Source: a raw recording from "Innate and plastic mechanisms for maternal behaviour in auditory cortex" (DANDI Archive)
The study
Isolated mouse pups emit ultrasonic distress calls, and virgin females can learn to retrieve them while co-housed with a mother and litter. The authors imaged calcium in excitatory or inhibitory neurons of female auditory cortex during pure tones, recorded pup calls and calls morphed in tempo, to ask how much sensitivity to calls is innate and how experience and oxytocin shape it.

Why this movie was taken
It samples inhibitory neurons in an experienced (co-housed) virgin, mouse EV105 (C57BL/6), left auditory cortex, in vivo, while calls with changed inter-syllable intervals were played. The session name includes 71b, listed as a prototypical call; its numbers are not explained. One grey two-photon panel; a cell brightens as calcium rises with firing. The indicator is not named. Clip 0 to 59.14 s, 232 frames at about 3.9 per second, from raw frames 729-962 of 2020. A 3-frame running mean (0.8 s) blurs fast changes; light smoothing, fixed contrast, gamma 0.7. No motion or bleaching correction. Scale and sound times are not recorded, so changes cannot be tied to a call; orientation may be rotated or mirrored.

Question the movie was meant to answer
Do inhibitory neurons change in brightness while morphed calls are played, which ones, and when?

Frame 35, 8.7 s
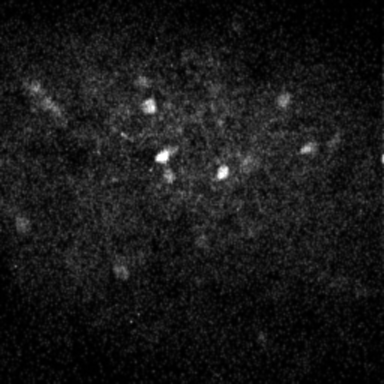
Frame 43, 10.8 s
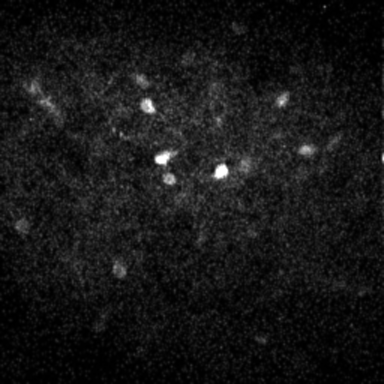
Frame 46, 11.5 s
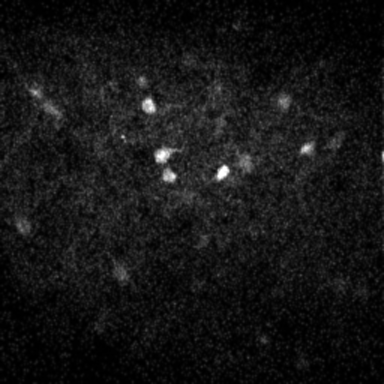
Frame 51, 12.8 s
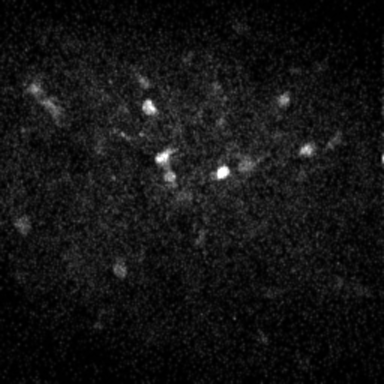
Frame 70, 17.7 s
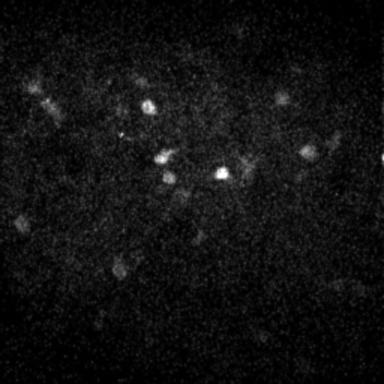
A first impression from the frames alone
Interneuron neuropil brightens in bouts about 10 s apart, with extra rises between them. Seen: the background glow rises quickly and falls more slowly, starting near 8, 18, 29, 39 and 49 s. Rises are about a fifth at 8, 29 and 39 s and about a tenth at 18 and 49 s, with smaller ones near 4, 22 and 46 s. The unlabelled margin changes much less. Known: neuropil calcium pools many neurites, so weak shared activity can show there before it shows in single somata. Inference: regular playback could pace the bouts, and the unequal sizes could reflect different tempo morphs or adaptation. Slow population or arousal fluctuation is the main rival, because off-rhythm rises also occur. Five events in one minute are too few to prove a period.

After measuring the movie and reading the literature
Background glow often follows a hidden 10-second clock
In an experienced virgin mouse's auditory cortex, the faint glow around labelled inhibitory neurons rose on 5 of 5 ticks of a 40-frame (10.2 s) clock; two of four other pup-call recordings followed the same clock and two did not, so the glow probably follows sound trials whose times were not stored.

The claim needs a sound log, a silent block and behaviour video. None exists here, so the cause is inferred. Two of five pup-call movies also fail to show the rhythm, including a second morph block from the same mouse.

Inhibitory neurons spread fine processes through the cortex; their pooled fluorescence is the haze between cell bodies. The first reader saw it brighten about every 10 s. That is confirmed: with somata masked and frames registered, it rises near 8, 18, 28.5, 38.5 and 49 s, by 8 to 19%. Five of five ticks exceed 5%, a level reached by 17% of all windows. Two further detected rises are off the rhythm, one during the largest image displacement.

Five events cannot prove a period alone, so I used the absolute frame clock. The rises start close to raw frames 760, 800, 840, 880 and 920. Laid over other clips, this lattice is matched by EV105 prototypical calls and EV44 morphed calls, but not by EV105's second morph block or EV31. Across those four movies, none used to define the lattice, the joint p is 0.0003, the test floor. At exactly phase 0, 15 of 27 ticks in all five call movies exceed 5%. A pure-tone movie fits a 20-frame lattice with rises up to 79% (p 0.04), but that spacing was chosen afterwards and its 40-frame fit is not significant (p 0.11).

Artefacts: removing motion leaves the rhythm. The rise scales with brightness, contradicting an offset but compatible with a gain change; unequal somatic changes argue against gain. In EV44 the labelled margin rises as much as the neuropil, and the tone movie does show frame-to-frame jumps at trial boundaries. Running means cannot create a 40-frame rhythm, though a one-minute excerpt can flatter or hide one.

Sound-evoked calcium in interneuron processes, one trial per 10.24 s, is the best explanation (about 80%). Trial-locked arousal, movement or an acquisition transient remain possible. Whether unequal sizes reflect tempo or adaptation is untested.

The record says inhibitory call responses were measured; the paper could not be opened. The nearest opened work treats striatal interneuron haze as a population readout. What is left as new is practical: missing trial timing may be recoverable from haze in some of these files. In EV105 the haze locks more uniformly than somata do (120 of 128 patches against 10 of 22 somata in main), but somatic noise could explain that.

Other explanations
Sound- or trial-triggered arousal or movement (about 9%, perhaps contributory): motion at lattice times is not exceptional in main (72nd percentile) but is high in EV105 prototypes (92nd); regression leaves the rise. Needs behaviour video; cannot be run.

Acquisition artefact at trial boundaries, including a gain or laser-power transient (about 6%): near-proportional scaling with brightness is compatible with gain. Against: somata change unequally (main -2 to +18%, EV105 prototypes -8 to +11%, EV44 -4 to +26%), though their own activity adds scatter; no boundary image jump in the call movies; two call movies lack it. In the tone movie the frame difference does jump, to 134-164% of mean at phases 0-1, as large fluorescence changes would also do.

Spontaneous or slow arousal fluctuation alone (about 4%): explains the 9-18 s decline and irregular EV31 rises, but not a shared frame phase.

Axial motion or offset (about 1%): offset contradicted; axial motion not testable in one plane.

Unequal sizes encode tempo or adaptation: cannot tell; five events, no stimulus order.

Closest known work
Nearest opened: PMC6338468. Neuropil of genetically labelled striatal cholinergic interneurons shows field-wide, fast-rising, slowly decaying bursts, interpreted as a mean-field readout of collective spiking. Same: interneuron-only label, haze as population signal, similar shape. Differs: striatum, endoscope, freely moving, not locked to sound trials.

PMC10345144 (opened): sound-evoked activity of PV, SOM and VIP neurons in mouse A1; passages read treat neuropil as contamination. Differs: somata, noise trauma, no pup calls.

PMC8387235 (opened): pup-call responses in virgin left auditory cortex by GCaMP6s photometry, a pooled signal. Differs: syn promoter, not inhibitory-only.

PMC13321355 (opened): brain-wide pup-call responses; cites the source paper. No interneuron neuropil in the passages read.

PMC4460767 (abstract only): VIP-cell sensory responses in A1.

Left as new: the trial clock recovered from interneuron haze in these deposited files, in 3 of 5 call movies. The biological principle is known.

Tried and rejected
Common offset: contradicted by brightness dependence in main, prototypes and EV44. A first binning had gone the other way in EV44 (10.0 falling to 7.5 raw units), but it binned on the same noisy baseline used for the difference; independent bins give 8.4 rising to 18.2 (the a check windows also use the movie's own phase).

Motion: regression leaves the rhythm.

Fixed phase-0 window on tones failed (0.4%, p 0.53); a lattice allowing latency gave p 0.04, and an earlier window 8 of 11. Both were adjusted after seeing the failure.

EV44 at exactly phase 0 was weaker (rank 5 of 40, p 0.03) than with latency allowed (p 0.0003); prototypes at exactly phase 0 ranked 4 of 40 (p 0.004).

20-frame rhythm in the second EV105 morph block: p 0.056, not claimed.

Could processing create it? A 3- or 5-frame running mean smooths over about 1 s and cannot make a 40-frame rhythm or a shared phase; fixed contrast and gamma were inverted and saturation is about 1% of soma pixels. One plane cannot separate axial motion. The excerpt is the real limit: 5 scoreable main-movie ticks, whereas the file would hold about 50, so a chance run of good trials in a clip, or of poor ones in the two non-locking clips, is possible.

